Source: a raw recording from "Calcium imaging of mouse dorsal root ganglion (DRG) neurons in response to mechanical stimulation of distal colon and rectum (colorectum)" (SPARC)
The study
The authors image mouse dorsal root ganglia (DRG), ex vivo and still connected to the distal colon and rectum, to characterise how colorectal sensory neurons respond to mechanical and chemical stimuli and where they lie across thoracolumbar and lumbosacral ganglia.

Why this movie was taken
It is one of many recordings of whole ganglia, not chosen for what it shows. It is the L2 DRG of a male mouse, 8.8 weeks, saline group (not explained further). VGLUT2 sensory neurons express GCaMP6f (brighter when calcium rises); only a small share of a ganglion's neurons serve the colon. The stimulus, inferred from the file name, is probably graded colorectal distension (15 to 60 mmHg); onset times are not recorded. Widefield. Top: fluorescence as deposited, reduced in size. Bottom: same field, aligned, each spot's rise over its baseline relative to its surroundings (black none, white 4%), lightly smoothed in space and time; whole-field changes are hidden, and focus shifts, movement or debris can light it up. Rings or crescents there during tissue shifts are probably dust. 175 frames, one in 20 of 3500, about 0.2 s apart over about 35 s (timed from this mouse's other recordings); brief events can be missed. Scale not recorded.

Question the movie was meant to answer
Do any neurons in this ganglion change their calcium signal during the recording, and if so, where, when and for how long?

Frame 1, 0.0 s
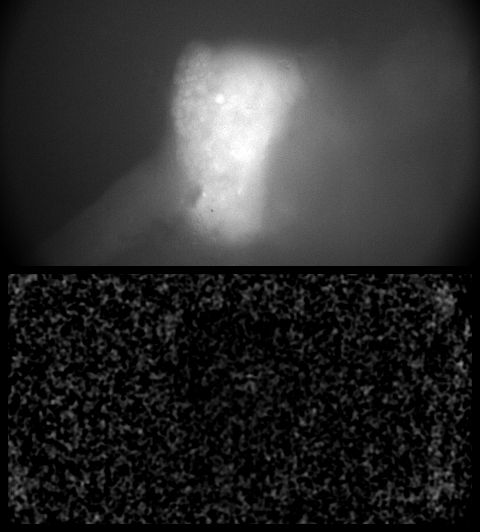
The L2 dorsal root ganglion is a cluster of sensory cell bodies, whose rounded outlines give its margin a cobbled texture; the dim strand leaving its lower end is probably a nerve or root carrying their axons. Each neuron is pseudounipolar: one axon branch runs to a peripheral target, the other into the spinal cord. In the few neurons that supply the colon, stretch of the gut wall would open mechanosensitive channels in the endings and fire action potentials. As these spikes invade the soma, voltage-gated calcium channels open and GCaMP6f brightens, typically rising within a fraction of a second and decaying more slowly as calcium is pumped out. Distension, if that is the stimulus, would therefore test which somata receive colonic traffic, and whether they fire briefly or throughout the stretch.

For now the ganglion looks quiet. VGLUT2 neurons glow together, blurred by light from deeper cells, and no soma-sized rise stands out from the fine noise in the change map. One round cell in the upper half is brighter than its neighbours, but a single frame cannot separate high resting calcium, perhaps from injury, from strong GCaMP expression or a position nearer the focal plane. Its brightness alone is not a response.

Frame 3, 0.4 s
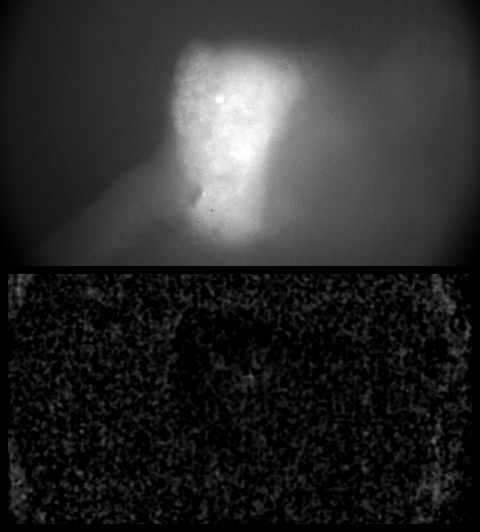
The ganglion stays at rest over these 0.4 s: no VGLUT2 soma shows a rise that separates from the noise, so there is no sign yet of a spike burst large enough to load a cell body with calcium. The bright round neuron in the upper half keeps its brightness and gives no matching signal in the change map. That points to a steady difference in resting calcium, GCaMP level or depth, rather than a transient.

One faint, flattened patch near the middle of the ganglion persists across the interval, already hinted at in the first frame. It is thinner than a soma and lies beside a small mark on the tissue, so a slight shift of the tissue or of debris probably explains it better than calcium entry, though a weak signal from a deeper cell cannot be excluded. Silence this brief says little about colonic input, since the distension may not have begun and a few isolated spikes could go undetected.

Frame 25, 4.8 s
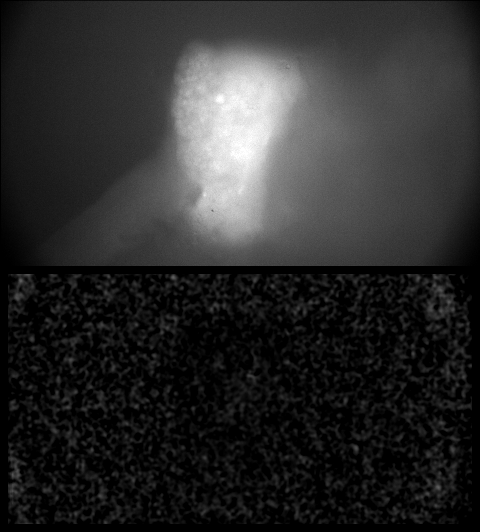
The ganglion remains quiet through these 4.4 s: no VGLUT2 soma brightens above the noise. The bright round neuron keeps its level throughout, which strengthens the reading of a steady difference in GCaMP level, resting calcium or depth.

The thin patch near the middle stays at the same spot beside the tissue mark throughout, slightly stronger near 2.8 s and somewhat weaker by the end. It never fills a soma outline, amounts to only about 1% of the local light, and lacks the quick rise and smooth decay expected as calcium enters with a spike burst and is then cleared. Slow movement of the mark therefore remains the likelier cause, although a slow calcium decline in a deeper cell cannot be excluded.

This longer silence argues against any new strong burst in the neurons near the focal plane. It does not exclude sparse spikes, deeper cells, or steady firing already included in the baseline. Either the colon has not yet been stretched, or its few afferents here are not responding detectably; the frames cannot tell which.

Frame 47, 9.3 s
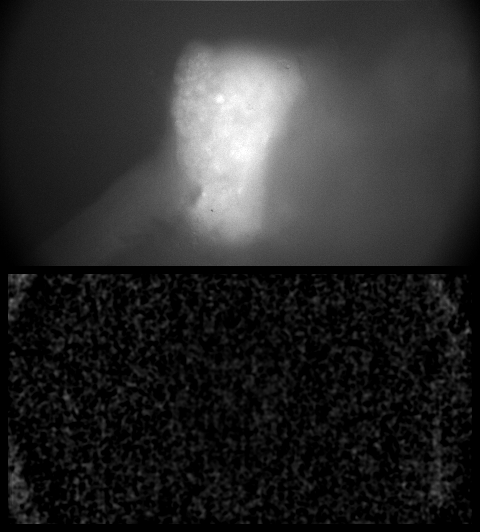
The ganglion stays quiet through another 4.5 s: no VGLUT2 soma shows a rise that fills a cell outline, and the bright round neuron stays steady. The thin patch near the middle persists faintly, wavering and weaker than before. Such a slow wane, without a fresh rise, still gives no support for a new spike burst. The broader signal lies at the edges of the field, beyond the ganglion, where there are no cell bodies to respond; small shifts against the uneven illumination probably cause it.

If the colon were already being stretched, a strongly driven afferent near the focal plane should have accumulated calcium over several seconds of repeated firing, and none is seen. The simplest readings are that distension has not begun, or that the few colonic neurons here lie deep or fire too sparsely. The cobbled margin keeps its fine texture, so a loss of focus is unlikely to be hiding a strong response.

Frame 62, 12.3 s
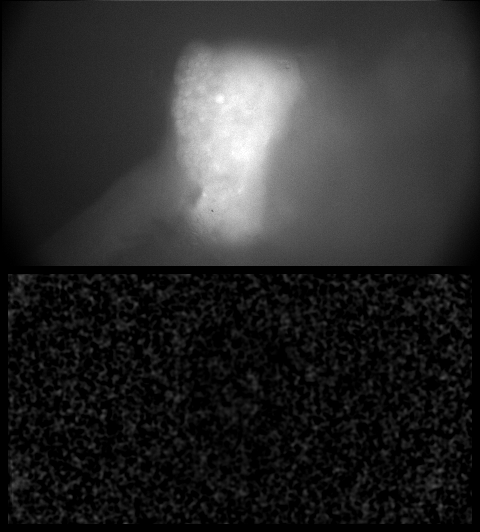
The ganglion remains without a response for another 3 s: no VGLUT2 soma gives a rise that fills a cell outline and persists, and the bright round neuron holds its level. The thin patch near the middle is still just detectable and continues to weaken without a new rise, so it adds no evidence for calcium entry there. The signal at the edges of the field weakens over the same period. As no ganglion cells lie there, its fading fits a small shift partly reversing and says nothing about neuronal activity.

Twelve seconds without a soma-sized transient suggests that these neurons have little spontaneous bursting; in healthy peripheral sensory neurons such activity is rare [PMC11017743]. A quiet background would make a later evoked response easier to recognise. It still cannot show whether the colon is being stretched, because its few afferents here may lie deep, fire sparsely or have thresholds that the current pressure, if any, does not reach.

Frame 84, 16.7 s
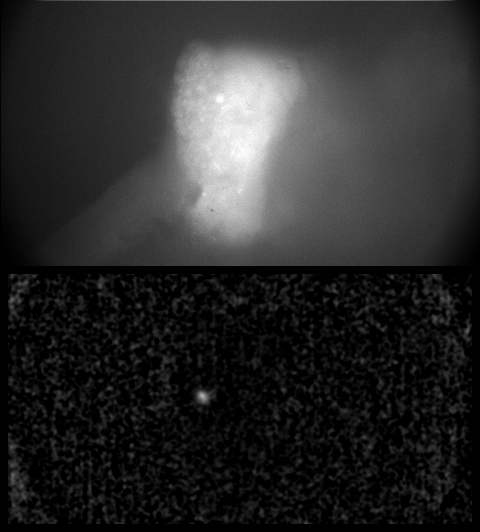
One neuron has now fired, the first convincing response in this ganglion. A compact, soma-sized rise appears at mid-height, a few cell widths in from the cobbled margin, below the steady bright neuron and separate from it. It is barely detectable at 14.5 s, reaches its peak of about 5% above its surroundings at 15.1 s, then falls to less than half of that by 16.5 s, without moving.

That rise within about half a second, followed by a fall that halves in roughly 0.9 s, fits a short burst of spikes opening voltage-gated calcium channels in the soma, then calcium clearance and GCaMP6f's own decay. Firing probably slowed or stopped soon after the peak, since sustained firing should have held the signal up. At 16.7 s the signal turns slightly upward again, a first hint of renewed firing. The ganglion shifts a little at 16.5 s, so movement could have contributed to this upturn, but not to the main rise more than a second earlier.

The rest of the ganglion shows no comparable rise, so the drive is selective; the thin patch near the middle fades out by about 14.5 s. A rapidly adapting colonic afferent answering the onset of stretch would look like this, but so would a spontaneous burst.

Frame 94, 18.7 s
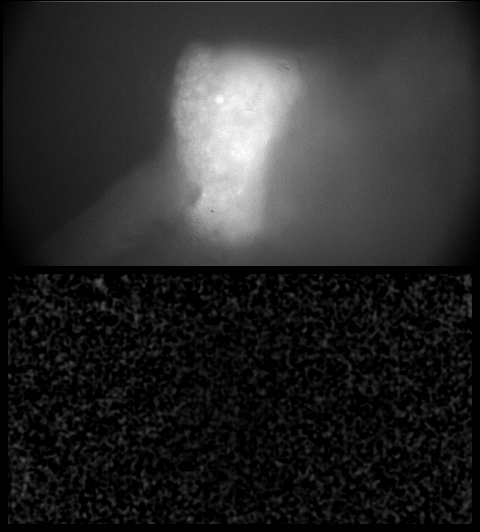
The responding neuron probably fires a second time before falling silent. Its calcium climbs to a second, smaller peak at 16.9 s, a little over half the height of the first, then declines smoothly, is barely detectable at 18.3 s and is gone by 18.7 s. The whole response has lasted about 4 s.

A single burst followed by clearance would not rise again in mid-decline, so renewed spikes probably let calcium back into the soma. The signal halves in roughly 0.6 s after this peak, about as fast as after the first. That fits pumps and exchangers removing calcium once firing stops or becomes sparse; in other DRG somata GCaMP6f usually returns to baseline within 1 to 2 s [PMC6513768].

The ganglion shifted slightly just before the second rise, which makes it less certain than the first. It then stayed in that position while the cell brightened and faded, however, and no other part of the ganglion brightened as much, so movement alone explains it poorly. The next shift, at 18.7 s, comes after most of the fade. No other soma joins in. Two bursts from an adapting afferent, or from a spontaneously active cell, could both produce this time course.

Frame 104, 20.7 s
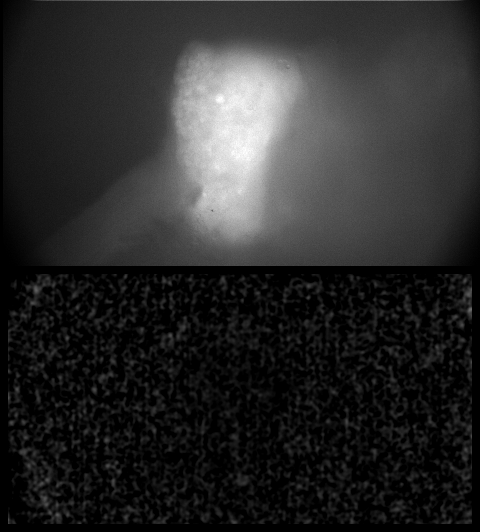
The ganglion is quiet again for these 2 s. The neuron that fired stays at baseline, with no further rise at its place near the cobbled margin, and no other VGLUT2 soma lights up convincingly above the flicker. The bright round neuron also holds its level. The only faint patches that build up lie at the corners of the field, beyond the ganglion, so they probably reflect small shifts against uneven illumination.

The two rises came within 2 s of each other, so a third at that spacing should have appeared by now. Its absence suggests that the bout has ended, though a spontaneous bout remains possible. If the colon is still stretched, this afferent has probably adapted, or now fires too sparsely for its soma to accumulate visible calcium. If the stretch has ended, its silence is simply a return to rest. A later, stronger step that made the same neuron fire again would favour a stimulus-driven response, but without onset times it would not prove one.

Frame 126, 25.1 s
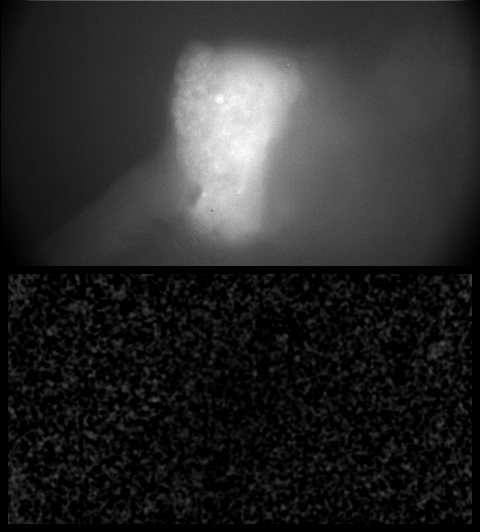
The ganglion stays silent for another 4.4 s. The neuron that fired gives no further rise at its place near the cobbled margin, no other VGLUT2 soma stands out from the flicker, and the bright round neuron holds its level. The patches at the field corners wax and wane, then largely fade by 25.1 s as the ganglion shifts back. A faint crescent just beyond the lower end of the ganglion also weakens after that return. No cell bodies lie at the corners, so movement explains these signals better than calcium.

The responding neuron has now been at baseline for more than 6 s, longer than its whole response. Since its calcium roughly halved in less than a second after each peak, leftover calcium should not be masking a new burst, so the cell is probably silent or firing only sparsely. If the colon is still stretched, that silence would favour a rapidly adapting afferent over one that reports maintained pressure. If the stretch has ended, or the burst was spontaneous, it says nothing about adaptation.

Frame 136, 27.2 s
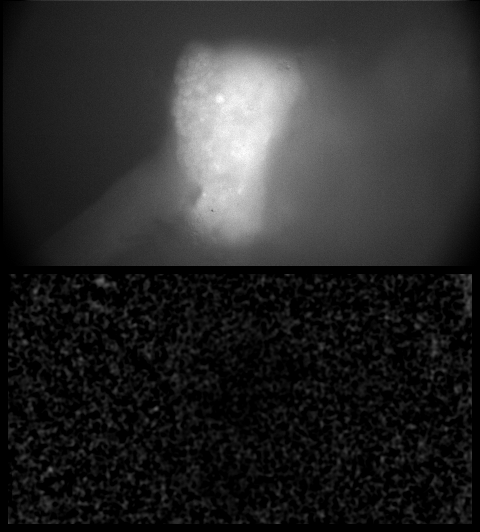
The ganglion stays at rest for another 2.1 s. The neuron that fired shows no further rise, no other VGLUT2 soma separates from the flicker, and the bright round neuron holds its level. Patches at the field corners build by 25.5 s and are largely gone at 27.2 s, when the ganglion begins a new shift and a few specks appear outside it. With no cell bodies there, and with both changes coinciding with movement of the field, displacement explains them better than calcium. The cobbled margin stays as sharp as before, so focus is unlikely to be hiding a strong response.

The responding neuron has now been quiet for about 8.5 s, so its two closely spaced rises remain a single bout. The absence of recruitment also means there is no sign of a stronger stimulus bringing in higher-threshold afferents. Either no such step has arrived, or this ganglion has few colonic neurons that the focal plane can reveal.

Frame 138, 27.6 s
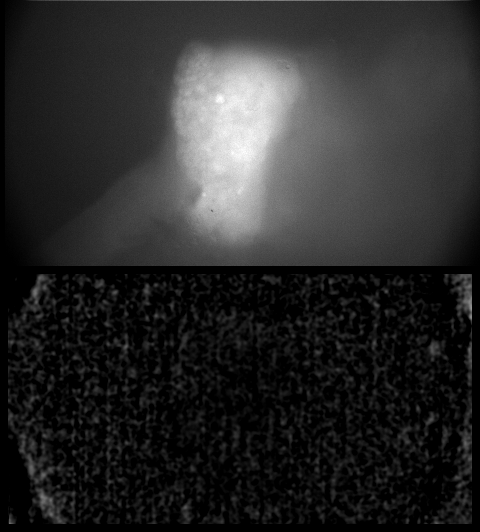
The ganglion moves over this 0.4 s, but its neurons stay at rest. No VGLUT2 soma gives a compact rise, the neuron that fired earlier shows no further burst near the cobbled margin, and the bright round neuron holds its level. Bands of signal appear by 27.4 s along both sides of the field and persist at 27.6 s. They lie beyond the ganglion and follow the edge of the illumination, so a sideways shift, which has reached somewhat under half a soma's width, explains them better than calcium.

The margin and the small bright cells near the lower end stay about equally sharp, so any movement in depth is small. Because the ganglion is still connected to the gut, a pull from a stretching or contracting colon could move it, but so could bath flow or stage drift. The shift therefore cannot be used to mark a distension step. No neuron fires detectably with it, although a weak or very recent response could be missed.

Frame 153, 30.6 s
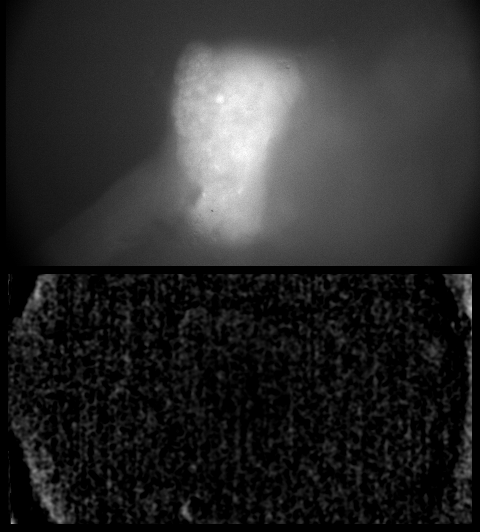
The ganglion stays displaced for these 3 s, and its neurons remain at rest. The neuron that fired gives no further rise and has now been at baseline for about 12 s, no other VGLUT2 soma lights up, and the bright round neuron holds its level.

A small crescent beside the lower end of the ganglion, fainter during the earlier shift at about 19 to 25 s, is visible at 27.6 s and clearer by 30.6 s. It curves instead of filling a cell outline, lies at the edge of the tissue, and strengthens while the bands at the field edges persist and a faint arc traces the upper cobbled margin. A ring of dust on the optics, against which the ganglion has moved, probably explains the crescent, and displacement explains the bands and arc better than calcium entry.

Because the shift is held rather than brief, it could reflect a sustained pull from the gut, but stage or bath drift would do the same. If the colon is being stretched now, no afferent near the focal plane is firing strongly enough to show it.

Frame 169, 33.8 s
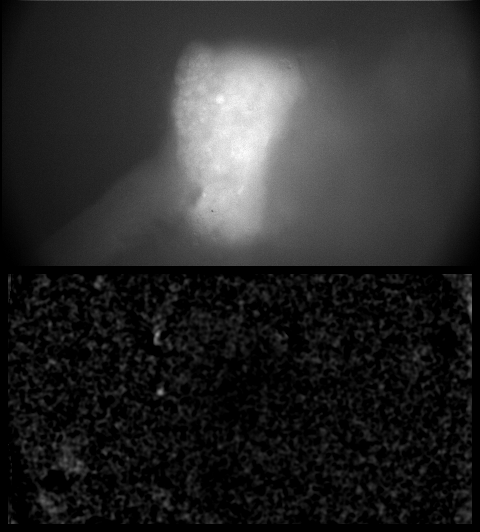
The ganglion shifts again between 33.6 and 33.8 s, ending a displacement held for about 6 s, while its neurons stay at rest. The bands at the field edges largely vanish and the crescent beside the lower end fades with them. That joint loss supports reading the crescent as dust against which the ganglion had moved.

A new crescent and a small compact spot appear just outside the cobbled margin. The spot alone could pass for a cell, but both arise together with the shift and lie where no VGLUT2 somata are visible, so dust is likelier than calcium entry.

The displacement could reflect a pull from the gut that was later released, but stage or bath movement remains possible. The neuron that fired has been at baseline for about 15 s and does not answer the return. So far only one neuron has responded convincingly, for about 4 s, and whether colonic stretch drove it remains open.

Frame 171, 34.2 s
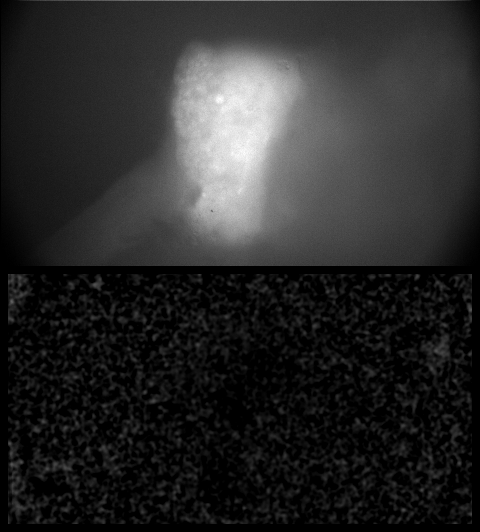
The ganglion settles over these 0.4 s and its neurons stay at rest. The compact spot and the crescent just outside the cobbled margin weaken together by 34.0 s and are essentially gone by 34.2 s. The responding neuron needed more than half a second merely to halve its signal after each peak, so a joint loss this fast, where no somata are visible, fits dust passing through the shift better than calcium clearance.

The neuron that fired shows no further rise after more than 15 s at baseline, the bright round neuron holds its level, and no other VGLUT2 soma stands out. Because movement can briefly mimic a compact cell, the evidence for that single response rests on its place within the ganglion and its roughly 4 s time course, with a main rise well clear of any shift. One cell active in a single bout would fit sparse colonic innervation, but without a repeat or a known onset, a spontaneous bout remains as possible as an adapting response to stretch.

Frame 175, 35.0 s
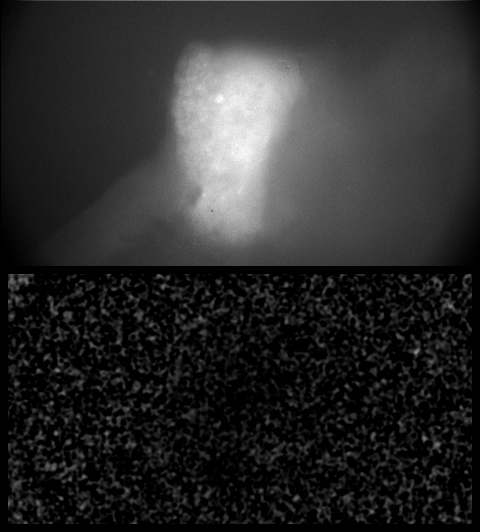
The ganglion ends the recording at rest. No VGLUT2 soma gives a compact rise that holds its place over these 0.8 s, the neuron that fired shows no further burst, and the bright round neuron holds its level. The flicker becomes stronger in the last frame both inside and outside the ganglion, so it is not firing; less smoothing at the end of the recording probably explains it, and it would make a very weak response harder to see.

Over the whole recording, one neuron near the cobbled margin responded convincingly, from about 14.5 to 18.3 s, with a main peak at 15.1 s and a smaller one at 16.9 s, then stayed at baseline for about 16 s. Calcium probably entered during two short trains of spikes and was cleared once firing stopped or became sparse. Such selective activity would fit very sparse colonic input: in one tracing study, neurons supplying the mouse distal colon lay mainly in L6, with far fewer in T13 to L1 and S1, and L2 was not listed [PMC11263295]. A neuron serving another target is therefore at least as plausible, and without a known stimulus onset this bout does not show what drove it. Deep or sparsely firing neurons may have gone undetected.

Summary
VGLUT2 sensory neurons in this L2 ganglion carry spikes from peripheral endings toward the spinal cord. Spikes that invade a soma open voltage-gated calcium channels, and GCaMP6f reports the calcium that accumulates. Distension, if applied, should therefore light up only the few somata that supply the colon.

No soma responded until about 14.5 s. One neuron near the cobbled margin then brightened to a peak at 15.1 s, about 5% above its surroundings, and fell to less than half of that by 16.5 s. It rose again to a smaller peak at 16.9 s and was back at baseline by 18.7 s. Calcium probably entered during two short spike trains. The signal halved in roughly 0.6 to 0.9 s after each peak, as expected for clearance once firing stops or becomes sparse. The cell then stayed at baseline for about 16 s.

No other soma responded convincingly. A faint thin patch beside a tissue mark waned slowly and was gone by about 14.5 s, without a transient. The ganglion was displaced sideways from about 27.4 to 33.6 s and shifted back by 33.8 s, but the crescents, edge bands and one cell-like spot seen then fit displacement and dust. The cobbled margin stayed sharp throughout.

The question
Yes, probably one neuron. It lies a few cell widths in from the cobbled margin at mid-height, below the steadily bright cell, and its calcium was raised from about 14.5 to 18.3 s. The frames at 14.5, 15.1, 16.5, 16.9, 17.7, 18.3 and 18.7 s show the rise, the dip, the second rise and the return. Those at 0.0, 12.3, 20.7, 30.6 and 35.0 s show no comparable soma response.

The movie answers the question partly. Place and duration are fairly clear for this cell, but it was active in only one bout, and deep, brief or weak responses, or a change shared by the whole ganglion, could be missed. In a related lumbosacral preparation, distension-sensitive colorectal afferents answered several 5 s steps between 15 and 60 mmHg [PMC6513768], which this single bout does not resemble. Splanchnic afferents can adapt rapidly and have high thresholds [PMC6288476], so a colonic origin is not excluded. Without stimulus times or tracing, the cause stays open.

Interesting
1. The responding neuron rose twice, at 15.1 and 16.9 s, the second time just after a slight shift of the ganglion. Two spike bursts could produce this, perhaps as an adapting afferent answered a further movement of its target. The second rise exceeded any change elsewhere in the ganglion over the same frames, but confidence that it is renewed firing is only moderate. Analysing all 3500 frames, then recording spikes and calcium together during timed distension steps, would test it.

2. The neuron fired without any visible response in its neighbours. Coupling between sensory neurons through surrounding glia is reported to increase after injury or inflammation, and in 3-month-old mice no dye coupling between neurons and neighbouring glia was found [PMC9916822]. Silence around the cell is thus expected in a saline mouse of this age, but one event is thin evidence, so confidence is low. Stimulating single somata with and without gap-junction blockers, in saline and inflamed mice, would test it.

3. The same neuron gave no comparable rise in the separate recording of this field named for mucosal shear. That would fit a cell that responds to stretch but not to shear, or one that fired spontaneously or serves another organ. Confidence is low. Repeated, timed distension and shear with retrograde tracing from the colon would separate these.

